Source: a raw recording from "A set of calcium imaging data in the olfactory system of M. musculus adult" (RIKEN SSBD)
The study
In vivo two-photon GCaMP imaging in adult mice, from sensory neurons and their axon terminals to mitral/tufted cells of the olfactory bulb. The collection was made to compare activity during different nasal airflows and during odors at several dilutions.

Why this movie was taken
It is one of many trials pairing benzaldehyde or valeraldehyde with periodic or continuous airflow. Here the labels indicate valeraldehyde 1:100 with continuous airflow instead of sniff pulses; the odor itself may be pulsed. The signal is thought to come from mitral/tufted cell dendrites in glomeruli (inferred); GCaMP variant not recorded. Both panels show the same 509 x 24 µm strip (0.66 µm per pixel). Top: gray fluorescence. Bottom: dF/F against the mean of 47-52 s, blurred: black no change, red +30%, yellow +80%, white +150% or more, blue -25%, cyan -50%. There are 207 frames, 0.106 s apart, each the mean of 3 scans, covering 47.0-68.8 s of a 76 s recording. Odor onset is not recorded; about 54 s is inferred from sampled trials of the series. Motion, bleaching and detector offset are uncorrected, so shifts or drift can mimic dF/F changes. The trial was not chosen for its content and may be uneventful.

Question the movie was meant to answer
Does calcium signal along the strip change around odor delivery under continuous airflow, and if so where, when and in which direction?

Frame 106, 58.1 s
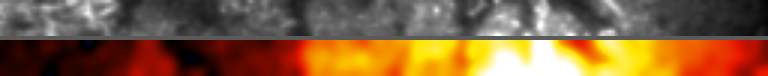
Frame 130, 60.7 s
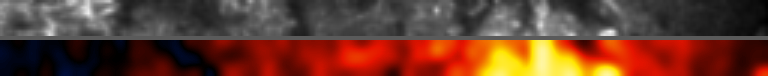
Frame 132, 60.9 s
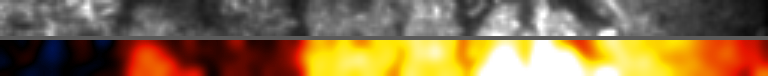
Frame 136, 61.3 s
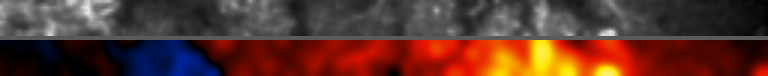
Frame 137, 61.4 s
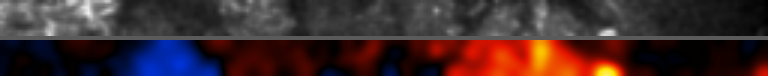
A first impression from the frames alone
A sub-region of the early patch goes below baseline during the odor train, while the adjoining core is still excited. Frames: the flank joins the first burst (55.4-55.7 s). In sampled troughs it then falls to baseline by about 56.9-57.6 s and is weakly negative, with a clear oblique border, at 59.4, 60.0 and 60.7 s. The core beside it stays near or above baseline at those times. At 60.9 s the flank is again weakly positive. The negative area overlaps the region that sinks at 61.3-61.5 s. The notes treat the undershoot as starting after the train. Inference: suppression may build up during odor and be masked by each burst. It could be local interneuron inhibition, a different dendrite population, or a neighbouring glomerulus cut obliquely.

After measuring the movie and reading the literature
Edge of a glomerulus dips between odor bursts
In the mouse olfactory bulb, a dim strip beside a small patch that brightens in bursts during odor falls below its resting level between bursts in three of four trials, and model fits suggest that both strip and patch are being suppressed throughout the odor, with larger bursts hiding this in the patch.

Two limits come first. The dip below baseline appears in three of four comparable trials and fails in the only repeat with the same odor (file 29). And the cause of the suppression cannot be tested here: there is no drug, no input imaging and only one depth.

In file 30 the strip responds with about ten bursts, 0.6 s apart, then a long undershoot. The oblique edge of one bursting patch brightens with every burst but falls to a late trough mean of -8%, lower than any of 4,000 random draws of pre-odor frames. At the same frames the core is +13% and the tissue beyond the edge +9% and +26%. Motion is too small to explain this, and pre-odor drift accounts for about 2%.

Placing the region from the other three trials gives -9%, -14% and -16% in files 30, 25 and 26, below every matched pre-odor sample, but 0% in file 29. The lowest point of the trough map lies in nearly the same place in all four. In the benzaldehyde trials the core also sits near zero between bursts, so the contrast in sign between core and edge is clear only in file 30.

Is suppression present during the train, as the reader guessed? I fitted core and edge in each trial as bursts plus one slow negative term. A term starting during the train beat one starting near or after its end in four of four trials for the edge and four of four for the core (BIC difference 24-86). On synthetic data without in-train suppression the same comparison gave -3 to +8. So masking by bursts is supported, but the suppression is not special to the edge: the core has it too. Its fitted rise is early, 0.15-1.4 s and loosely constrained, so growth through the train is not shown. Two simpler arguments I first used did not survive simulation and are withdrawn. The real differences are also smaller than in synthetic in-train data, and the edge/core ratio varies between trials, so a single shared signal is too simple.

A positive mixture of core and neighbors fails for valeraldehyde. For benzaldehyde it succeeds only by borrowing a distant suppressed field, so hidden out-of-focus tissue remains possible, as does part of another glomerulus. Averaging three scans per frame would make dips shallower rather than create them.

The likely source, Iwata and colleagues 2017, was not readable. The nearest opened paper, PMC8059884, reports biphasic whole glomeruli. What remains new is a fixed edge region alternating in sign beside a positive core, clear in one trial: a modest case of known behavior. A depth stack would decide whether edge and core share a glomerulus.

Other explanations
1. Suppression begins only when the train ends. Disfavored in 8 of 8 fits. It also cannot by itself give flank dips in the train. About 10%.
2. Passive mixing of core with positive neighbors. Residual at late troughs -0.145 (30) and -0.075 (29), with core and neighbors alone -0.040 (25) and -0.124 (26). Against this verdict: adding all regions removes it for benzaldehyde (+0.023, +0.016), but by borrowing the distant far-right field. Mixing with an unseen suppressed out-of-focus source is not excluded. About 10% as sole cause.
3. A separate glomerulus, or edge dendrites with different input, cut obliquely. For: fixed oblique border, flank/core suppression ratio changing with odor. Against: core and flank burst in phase and undershoot together in 4 of 4 trials. About 20%; compatible with the best explanation.
4. Interneuron inhibition specific to the flank. The fits place suppression in the core too, in 4 of 4 trials; no direct test possible. About 10%.
5. Artefact. Motion is too small and offset cannot change the sign. Vessel dilation and absorption were not measured. About 5%.
Overlapping, so not summing to 1.

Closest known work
Nearest opened: PMC8059884 (passages read). Glutamate and calcium imaging on M/T dendrites; biphasic excitation plus suppression in 3.5% and pure suppression in 7.2% of glomerulus-odor pairs (glutamate); suppressed M/T calcium nearly always comes with reduced glutamate. Same: excitation and suppression in one glomerulus. Left as new: a fixed sub-region whose sign alternates burst by burst beside a core that stays positive (clear in 1 trial, file 30).
- PMC6597857 (passages read): inhalation-linked phasic suppression, 9% of mitral and 2% of superficial tufted responses; depends on baseline activity. Single cells, slow inhalation.
- PMC5890244 (passages read): sister M/T cells of one glomerulus with opposite-sign responses; spikes.
- PMC8474650 (passages read): M/T glomerular output adapts, some glomeruli switch polarity; whole glomeruli.
- PMC6265328 (passages read): microdomains within glomeruli, about 5% in normal mice; sensory input only.
- PMC11908152 (passages read): suppression of M/T glomeruli grows with excitation level.
- PMC6474342, Economo 2016: not in the open collection.

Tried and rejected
- Per-burst decay floors: withdrawn; in simulation they do not recover the true floor (-0.19 or +0.01 for a true -0.5).
- Matching the decline after the last burst to earlier ones: withdrawn; both models predict similar values.
- First forward model with fixed burst timing: residuals up to three times noise, rise constant at its bound; replaced by a check.
- ROI chosen on file 30: replaced by leave-one-trial-out ROI; file 29 then fails.
- Color-scale artefact: effect is in the gray panel.
- Could processing have made it? Each frame averages 3 scans (0.106 s), which can make dips shallower, not negative. Display smoothing and blur mix neighbors; in file 30 neighbors are positive. The black level of the gray panel is unknown, so sizes are uncertain but not signs. Only 47-68.8 s and one plane are shown; out-of-focus light is not excluded.
- Files 31 and 28 as replicates: rejected.
- Source paper searches: not found.

